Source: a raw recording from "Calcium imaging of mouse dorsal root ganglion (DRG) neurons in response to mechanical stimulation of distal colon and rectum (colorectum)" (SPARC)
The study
The authors image mouse dorsal root ganglia (DRG) still connected to the distal colon and rectum, and record sensory neuron responses to mechanical and chemical stimuli at the colorectum, to characterise its afferents and map where they lie across thoracolumbar and lumbosacral ganglia.

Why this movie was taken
It is one of many recordings in the collection. It shows the L2 ganglion of mouse 20200826 (zymosan group), live ex vivo, widefield. VGLUT2 sensory neurons express GCaMP6f (brighter when calcium rises). The stimulus, read from the file name, is probably graded distension (steps from 15 to 60 mmHg); onset times are not recorded. Left: fluorescence as deposited, reduced in size. Right: the same field, aligned, showing each spot's rise over baseline relative to its surroundings (black none, white 6%), lightly smoothed in space and time. The right panel hides changes shared by the whole field, and focus shifts, movement or debris can light it up; rings or crescents that appear when tissue shifts are probably dust on the optics. One frame in 7 of 1225 was kept (175), so brief events can be missed. No time stamps (complete recordings of this series last about 30 to 35 s) and no scale. Only a small share of a ganglion's neurons serve the colon.

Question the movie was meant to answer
Do any neurons in this ganglion change their calcium signal during the probable colorectal distension, and if so which, when and for how long?

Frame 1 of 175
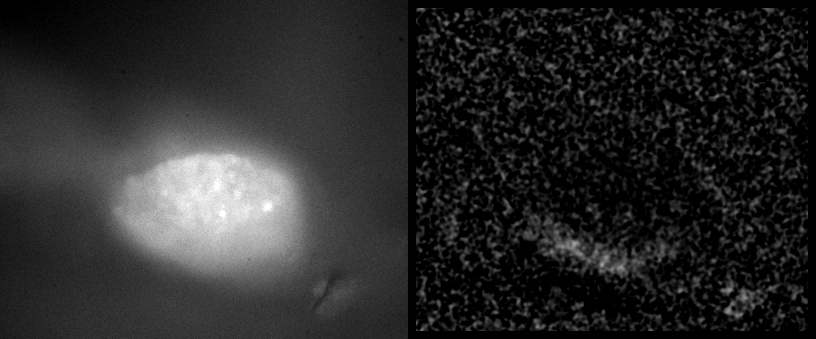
The L2 ganglion holds the cell bodies of sensory neurons, each sending one axon branch to peripheral tissue and another into the spinal cord. In colonic afferents, stretch of the gut wall opens mechanically gated channels at the endings. Spikes then travel up the axon and into the soma, where voltage-gated calcium channels admit calcium and GCaMP6f brightens. From other work, low-threshold afferents respond to mild distension and high-threshold ones only near noxious pressures, so stepping from 15 to 60 mmHg should separate them. Zymosan, which inflames or sensitises the colorectum, may lower those thresholds. Few L2 neurons supply the colon, so any response should be confined to scattered round somata.

The ganglion now appears to be at rest. GCaMP6f fluoresces throughout it, and a few somata near the middle and toward one end stand out. Their brightness could reflect higher resting calcium or more indicator, or simply better focus, and they show no matching rise over baseline. The only clear relative increase is a diffuse band along one long margin, far broader than a cell. It is probably a slight tilt or focus difference from baseline rather than firing, so no neuron can yet be called active.

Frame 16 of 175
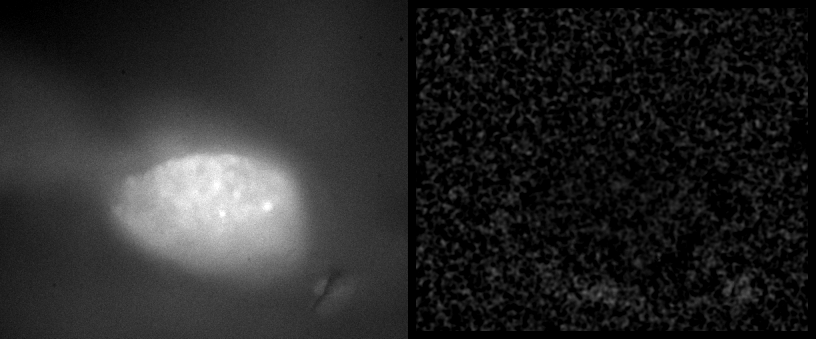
The ganglion has begun to slide toward its narrow end, where a blurred nerve or root trunk joins it, and no neuron has visibly responded. From frame 8 the in-focus somata moved that way by about 0.4% of the ganglion's length within roughly 1 s. Ganglia in other distension recordings of this series also begin to move around frame 8, so the first pressure step probably started then and the filling colon tugs the attached nerve.

A second, briefer change came later. The band along the long margin held its place and shape until frame 14, dimmed at 15 and was almost gone by 16, leaving a faint patch just outside its former position. The crescent at the blunt end and the signal over the object beside the ganglion faded with it. The tissue of that margin lost about 6% of its fluorescence while the middle somata barely moved, so the margin probably dipped out of focus. Calcium clearing from independent somata would leave cell-sized spots decaying at their own rates.

The bright somata in the middle and near the blunt end show no rise over baseline.

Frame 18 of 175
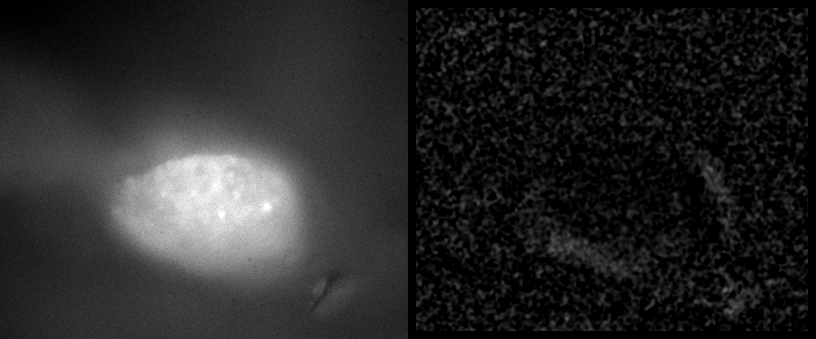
The long margin of the ganglion has sprung back into focus, and its neurons still show no response of their own. At frame 17 the faint patch outside the margin persisted. By frame 18 it had given way to the band just inside that margin, and the crescent at the blunt end had returned too, as had some signal around the object beside the ganglion. The bright somata in the middle and near the blunt end show no rise over baseline.

If the recording lasted about 35 s, this reversal took roughly 0.2 to 0.4 s. GCaMP6f can rise that fast, but synchronous firing would not be expected to outline the edges of the tissue or include an object outside it.

The in-focus somata did not return with the margin; they remain displaced toward the narrow end. The dip was therefore a brief event on top of a held pull. A twitch of the distending gut could do this, as could a knock or flow pulse, and nothing here separates them.

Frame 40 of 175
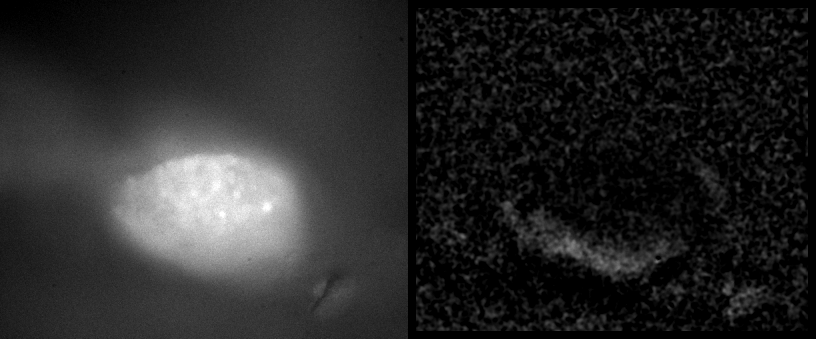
The ganglion stayed pulled toward its narrow end until about frame 31 and was then let go, and still no neuron shows a response of its own. At frames 32 to 33 the in-focus somata slid back toward the blunt end by about 0.3% of the ganglion's length and remained there until about frame 39. The slide that began near frame 8 thus lasted some 24 frames, about 5 s if the recording lasts 35 s. That matches the 5 s pressure steps published for this preparation (PMC6513768), so the first, mildest step probably ended here.

The band inside the long margin regained its starting strength by about frame 22 and stayed through frame 40. Its tissue is as bright as at the beginning of the recording, so the band marks the well-focused resting position rather than a new tilt. Calcium in deep, blurred neurons could also glow diffusely, but would be unlikely to trace the outline so smoothly. The blunt-end crescent became clearer at frame 33, with the slide.

The bright somata remain steady, so any colonic afferents in view are silent, below detection or not yet at threshold.

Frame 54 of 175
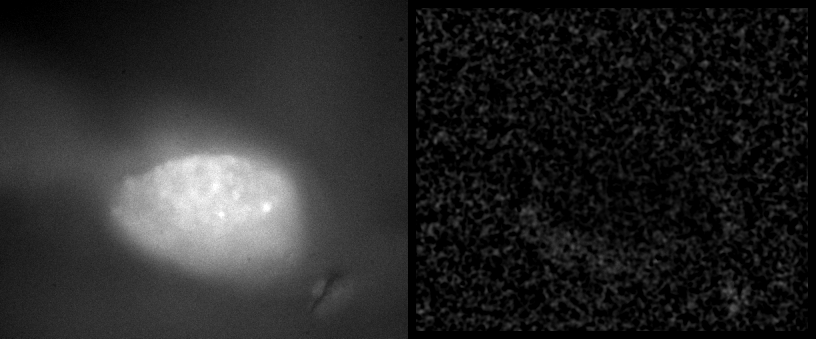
The ganglion has been pulled toward its narrow end again, and its long margin is now slipping out of focus; no neuron has visibly responded. At frames 40 to 41 the in-focus somata slid that way by about 0.4% of the ganglion's length, and they have stayed there. The onset comes about 33 frames after the first slide and recurs at the same frame in other distension recordings, so it probably marks the second pressure step.

The band along the long margin stayed strong to about frame 47, then dimmed along its whole length to a trace by frame 54, roughly 1.4 s if the recording lasts 35 s. The margin's own fluorescence fell only 2 to 3%, mostly between frames 48 and 50, while the strip just outside it filled in. That pairing suggests light spreading from a defocusing edge. Calcium pumped out of somata after firing could also fall over a second or two, but would not brighten the space outside. The blunt-end crescent and the signal over the neighbouring object weakened too.

The bright somata remain steady with the movement signal low, making a missed strong response there less likely.

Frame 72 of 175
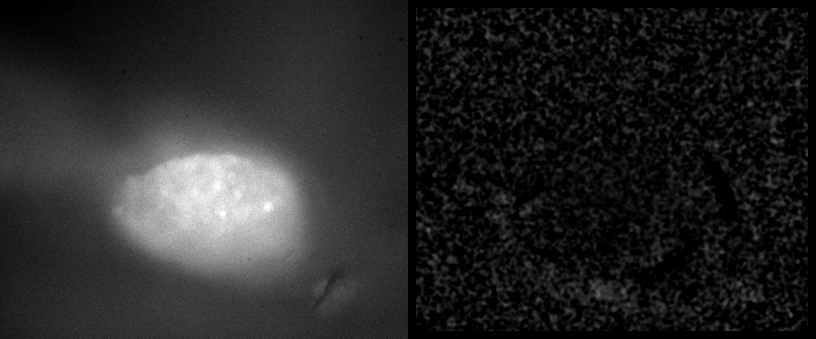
The second pull held and was then released, and no neuron has visibly responded. From frames 55 to 64 the ganglion stayed displaced toward its narrow end, with the long margin about 4% dimmer than at the start and only a faint patch just outside it. At frames 64 to 65 the in-focus somata slid back toward the blunt end by about 0.4% of the ganglion's length, and by 66 the band inside the margin had returned with the signal at the neighbouring object. The pull had lasted frames 41 to 64, about 5 s if the recording lasts 35 s, much like the first.

Two holds of equal length, with more defocus in the second, fit a pressure staircase tugging progressively harder on the nerve. Spontaneous contractions or irregular flow would not be expected to repeat on such a schedule.

The band was still clear at frame 71. At 72 it fades and a dark arc follows the blunt end, but the unsmoothed fluorescence of the margin has hardly changed, so smoothing in time may exaggerate that swap.

The bright somata stay flat through both states, so their brightness still reads as resting.

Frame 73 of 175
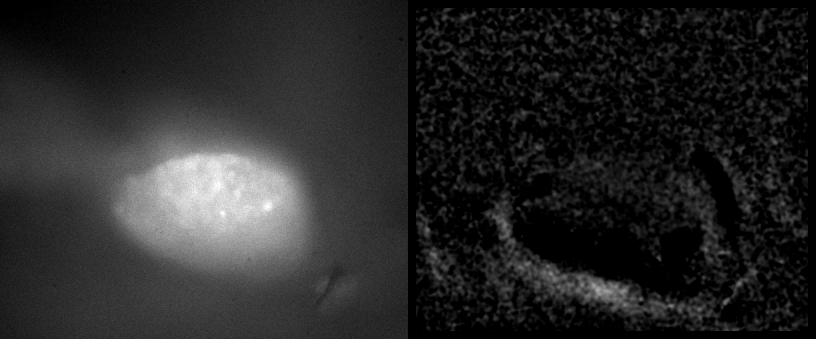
The long margin of the ganglion has suddenly dropped out of focus, probably as a third and stronger pressure step begins, and no neuron has visibly responded. Within one sampled step, about 0.2 s if the recording lasts 35 s, the margin's tissue lost about 11% of its fluorescence, while a continuous band appeared outside it and wrapped toward the narrow end. At the blunt end a dark arc lies outside and a weak rise within.

The in-focus somata moved by only about 0.2% of the ganglion's length, whereas the neighbouring object jumped about four times as far. The ganglion therefore tilted, or its margin sank, more than it slid. Spreading light from a defocused edge explains the outside band, since neurons cannot brighten the space beyond the ganglion.

The onset follows the previous pull by about 32 frames and recurs at frame 73 or 74 in other distension recordings, which favours a pressure step over a knock or stray flow.

The bright somata still show no separate rise, although weak responses in the suppressed strip would now be hidden.

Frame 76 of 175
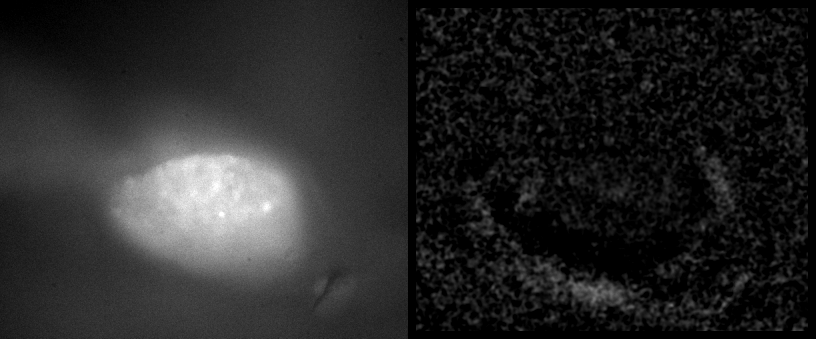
The ganglion is settling into a pull toward its narrow end while its long margin partly regains focus, and no neuron has shown a clear response. The margin was dimmest at frame 74, then recovered about two thirds of its loss by 76. Over the same frames the in-focus somata slid toward the narrow end by about 0.6% of the ganglion's length, the same direction as in the two earlier pulls. The initial lurch therefore looks like an overshoot at the start of a pressure step, not a knock that springs back to rest, though a brief gut contraction could add to it.

The dark arc at the blunt end had gone by frame 75, and by 76 a weak crescent had replaced it. The band outside the long margin is fading, with tissue inside it still suppressed.

A small patch brightened near the narrow end, close to a spot that was dark at frame 73. Such a reversal suggests a shifting edge, though only persistence through later movement could make it a candidate soma. The bright somata remain without separate rises.

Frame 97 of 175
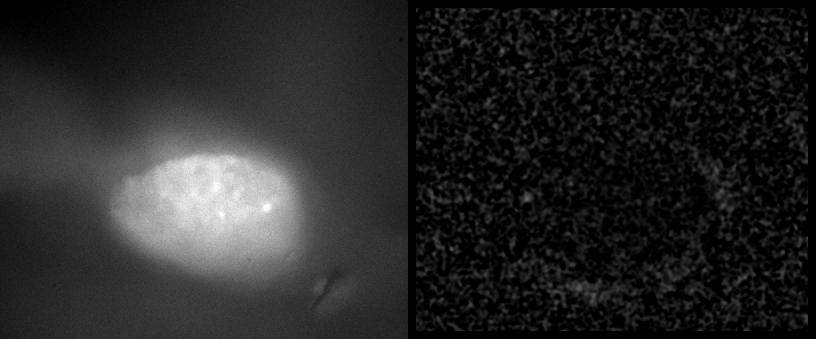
The third pull held for about 5 s and has just been released, and one possible responding neuron has appeared near the narrow end. The in-focus somata stayed displaced toward that end through frame 96. The long margin kept a moderate defocus to about frame 83, deepened at 84 to 85, and stayed strongly suppressed to 96 with a dark arc outside the blunt end. At frame 97 the margin regained its earlier brightness in one sampled step, about 0.2 s if the recording lasts 35 s. A hold from frame 73 to 96 matches the earlier two in length, so this is probably a third distension step ending rather than a second lurch; the deepening partway through could be the gut contracting against the pressure.

A compact, roughly soma-sized rise peaks at frame 97 about where the small patch lit at frame 76. It was already faintly present at frame 96. Its clarity with little edge signal makes calcium entry in a single neuron plausible. It remains faint, however, and a bright cell slightly out of register could look the same, so persistence must decide. The previously bright somata show no distinct rise.

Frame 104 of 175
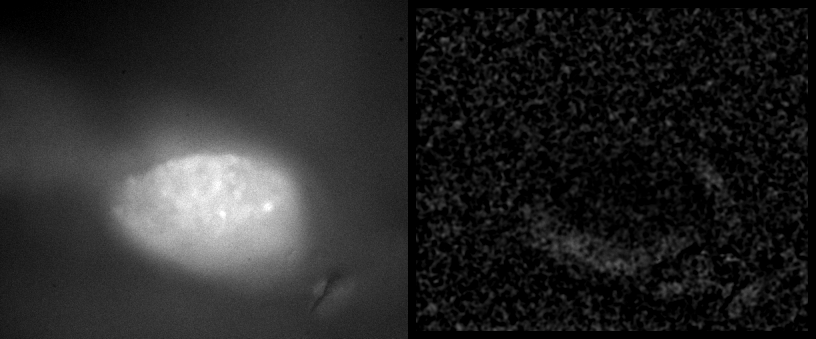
The candidate neuron near the narrow end has failed the persistence test, and the ganglion has slid back to its position between pulls. Between frames 97 and 98 the in-focus somata moved toward the blunt end by about 0.5% of the ganglion's length, completing the release, and they have stayed there. The soma-sized rise was almost gone by frame 98 and absent by 99, about 0.4 s after its peak if the recording lasts 35 s. Its loss coincides with that slide, and somatic GCaMP6f signals usually fade more gradually, so a bright cell briefly out of register explains it better and I withdraw it as a likely response.

The band inside the long margin reappeared faintly at frame 98, built up to about 102 and persists at 104. The neighbouring object joined from frame 99, and the blunt-end crescent became clear by 101 to 103 before weakening. The margin is again close to the focus it had before the third pull, so the band reports recovery of the tissue rather than a new displacement.

The bright somata still show no separate rise, so no distension response is identified.

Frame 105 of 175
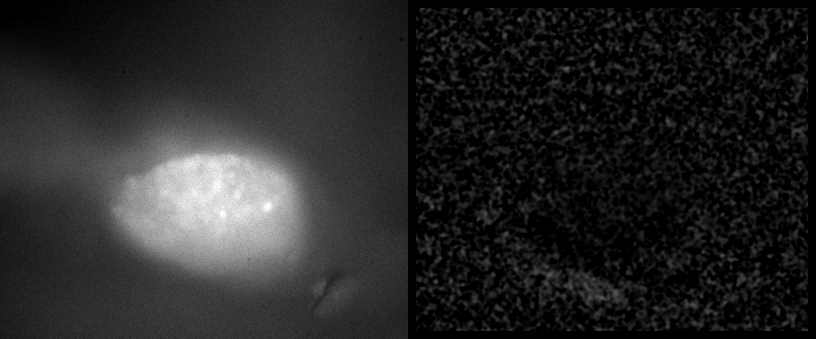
The ganglion remains at rest between pulls, and still no neuron shows a response of its own. The band inside the long margin seems to give way to a fainter one just outside it, and the blunt-end crescent and the signal at the neighbouring object fade. However, the unsmoothed fluorescence of the margin has fallen by less than 1% since frame 104 and the in-focus somata have not measurably moved. The apparent flip is therefore mostly produced by smoothing across neighbouring frames and cannot be read as an abrupt movement or as calcium clearing.

The bright somata remain without separate rises.

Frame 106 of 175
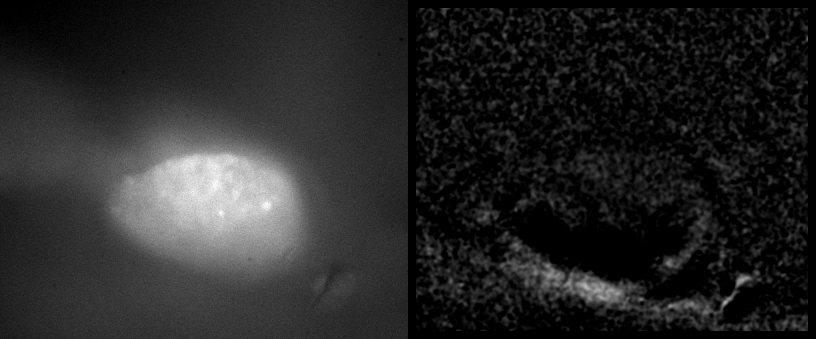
The ganglion has been pulled abruptly toward its narrow end, most strongly so far, and no neuron shows a response that can be separated from the movement. Within one sampled step, about 0.2 s if the recording lasts 35 s, the in-focus somata slid about 0.9% of the ganglion's length that way, and the long margin lost about 14% of its fluorescence as it went out of focus. The band outside that margin strengthened and lengthened. The blunt end has a dark arc outside and a weak rise within, and the neighbouring object moved too, lighting along its crease.

At frame 73 the margin defocused before the somata slid; here both happened together. The onset comes 33 frames after that one, keeping the spacing of the earlier pulls, and recurs at frames 106 to 107 in other distension recordings. It is therefore probably the fourth and highest pressure step tugging the nerve, rather than irregular flow or random contractions.

A compact patch inside the blunt end belongs to the edge crescent, so it is not a candidate neuron. Weak responses in the suppressed strip would be hidden.

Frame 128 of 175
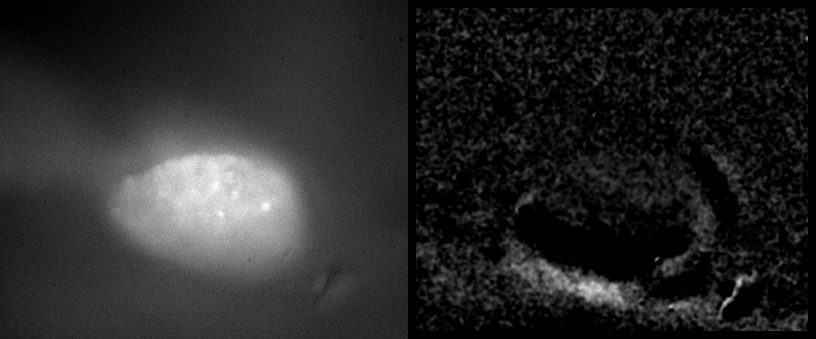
The ganglion is being held at its furthest displacement toward the narrow end, and no neuron shows a response separable from that movement. The somata have stayed there from frame 106 to 128, about 4.5 s if the recording lasts 35 s, and crept slightly further, so the pull is sustained. The long margin remains about 12 to 14% dimmer than before. The band outside it and the suppressed strip inside it strengthened by frame 110, and the dark arc outside the blunt end deepened.

A sustained pull from a colon held at high pressure is the most likely cause, given its timing; tonic contraction of the gut wall could contribute. If so, noxious distension is reaching the gut while the visible somata stay silent.

A small, curved rise near the narrow end recurs with varying strength along the edge of the suppressed strip, so it is probably displaced tissue rather than a firing soma. The half of the ganglion opposite the long margin dimmed by about 2%, so its faint relative rise only means that it dimmed less than the rest. The bright somata remain without separate rises, although weak responses in the strip would still be hidden.

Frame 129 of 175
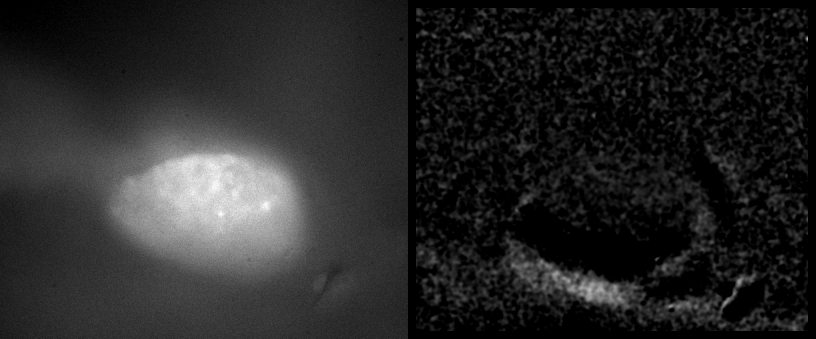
The ganglion is still fully held in its displaced position, and no neuron has visibly responded. The band outside the long margin, the dark arc outside the blunt end and the curved rise near the narrow end all weakened a little over this single step. The unsmoothed fluorescence of the margin and the position of the in-focus somata are unchanged, however, so the pull has not measurably eased and the fading comes from smoothing across neighbouring frames.

The curved rise near the narrow end weakened along with the edges, which supports reading it as displaced tissue. A tiny paired bright and dark spot near the blunt end is much smaller than a soma and is probably dust. The bright somata still show no separate rise, and the suppressed strip could still hide weak responses.

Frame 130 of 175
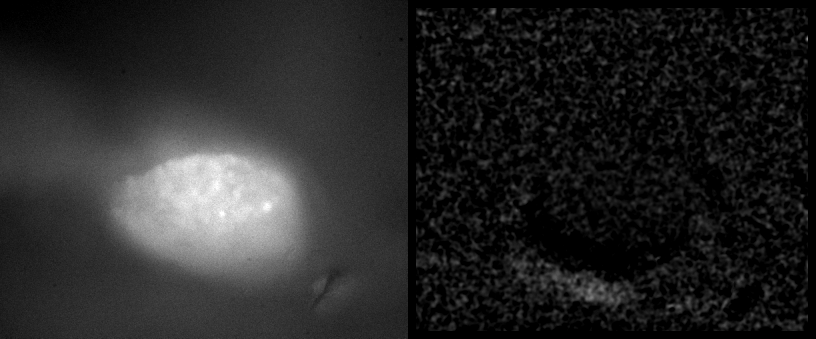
The ganglion has been let go from its strongest pull, and no neuron shows a response of its own. Within one sampled step, about 0.2 s if the recording lasts 35 s, the in-focus somata slid back toward the blunt end by about 0.7% of the ganglion's length, and the long margin regained roughly three quarters of the fluorescence it had lost. The dark arc outside the blunt end and the signal along the neighbouring object's crease all but vanished. The suppressed strip looks slower to refill, but that lag comes largely from smoothing in time; slide and focus recovered together.

The hold lasted from frame 106 to 129, about 5 s and equal to the earlier ones, and its release falls at the same frame in other distension recordings. Pressure dropping at the end of the fourth step is therefore the best explanation.

The faint relative rise over the opposite half of the ganglion faded in the same step, which supports movement over calcium. The bright somata show no separate rise as the tissue returns.

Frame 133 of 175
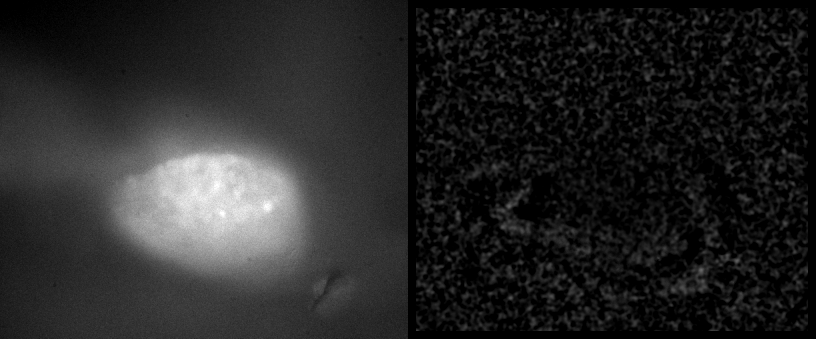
The ganglion is creeping back toward its blunt end after the strongest pull, and no neuron is left glowing where the movement had hidden the tissue. The suppressed strip inside the long margin has refilled and the band outside it has gone. Somatic calcium usually outlasts firing, so a strong response late in the hold should have left cell-sized spots in that strip. Instead there is only a faint, broad rise, strongest at frame 133, which makes such a response less likely but leaves weak or earlier ones open.

The recovery is incomplete. Since frame 130 the in-focus somata have slid a further 0.3% of the ganglion's length toward the blunt end, and the long margin remains about 2% dimmer than before the pull. A thin, angled rise with a dark partner outlines the narrow end at frames 132 to 133, as slightly displaced tissue would. Slow relaxation of the stretched nerve, or of the gut wall behind it, could produce this creep.

That angled rise follows an edge, so it is not a candidate soma. The bright somata show no separate rise.

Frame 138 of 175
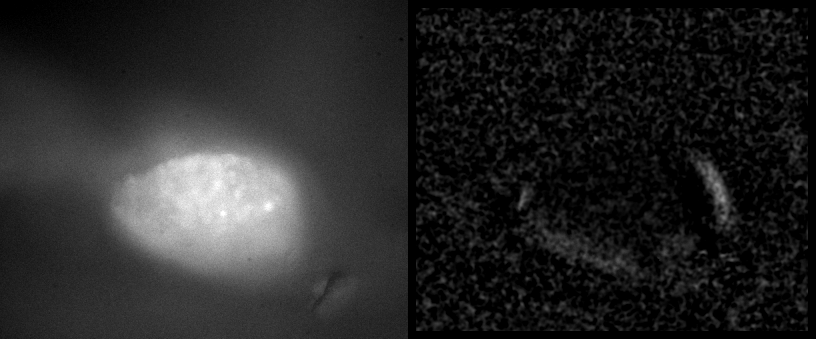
The ganglion has swung back through baseline into the displacement or tilt opposite to its long hold, and no neuron shows a response of its own. The band inside the long margin built gradually from frame 134 and was clear by 136, so the broad rise I noted at 133 was probably its beginning.

A second, faster movement followed. The blunt-end edge brightened faintly at frame 137, then became a strong crescent with a dark strip inside it at 138, about 0.4 s in all if the recording lasts 30 to 35 s. That pairing fits the edge moving outward, away from the narrow end, although imperfect alignment could exaggerate it. A smooth arc much longer than a soma is not the pattern expected of scattered colonic afferents.

The small streak left at the narrow end lies on the earlier edge signal, so it is a poor candidate neuron. A gut contraction, pressure change or bath flow could drive this swing. The bright somata remain without separate rises.

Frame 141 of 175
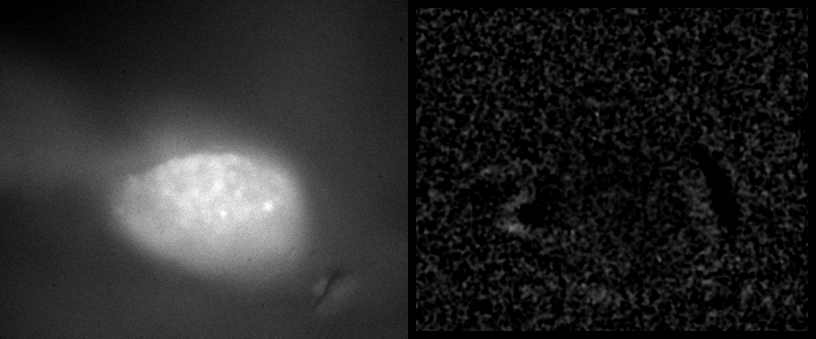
The ends of the ganglion rocked in and out while its in-focus somata kept creeping toward the blunt end, and no neuron shows a convincing response. The blunt-end crescent peaked at frame 139, nearly vanished at 140, and by 141 had reversed into a dark arc with a weak rise inside it. The narrow end changed to match, with a curved rise around a dark patch. This took about 0.4 s if the recording lasts 35 s. The somata in the middle moved steadily the other way, by about 0.2% of the ganglion's length since frame 138, and did not reverse. The swing is therefore a change in the blurred, deeper edges, probably a small tilt or focus wobble, not a slide of the whole ganglion.

No earlier pull had this form, so a knock, flow pulse or spontaneous gut contraction is more plausible than a pressure step. Background fluorescence also began to rise at frame 140, including beyond the ganglion, which neuronal calcium would not explain.

A roundish, soma-sized patch inside the blunt end was clearest at frame 139, but it bordered the suppressed strip and was lost by 141, so it is probably displaced tissue. The bright somata remain without separate rises.

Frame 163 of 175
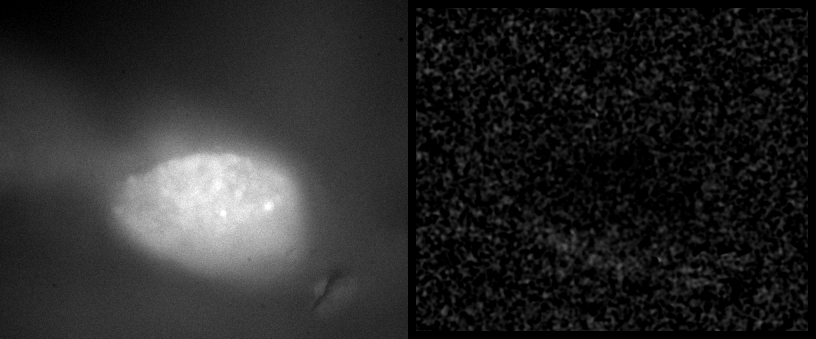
The ganglion has come to rest in its stillest state of the recording, and no neuron shows a response of its own. The edges rocked once more: the blunt-end crescent came back at frames 143 to 144 and was gone by 145, as was the curved rise at the narrow end. That lost rise therefore marked displaced tissue, not a firing soma. Since then the in-focus somata have held still, about 0.3% of the ganglion's length beyond their starting position toward the blunt end.

The whole field brightened between frames 139 and 144, by about 5% in most areas outside the ganglion, and stayed up. A rise shared by empty field points to stray light, illumination or bath changes, not to somatic calcium.

The faint band inside the long margin emerged around frame 148 and was somewhat clearer from 156 to 163. The margin is slowly regaining brightness, so it is probably easing back into focus rather than being pulled again.

With the edges this still, a sustained, strong soma-sized rise should have been visible, yet the bright somata stay flat. Any colonic afferents in view are probably silent, out of focus or responding too weakly or briefly to detect.

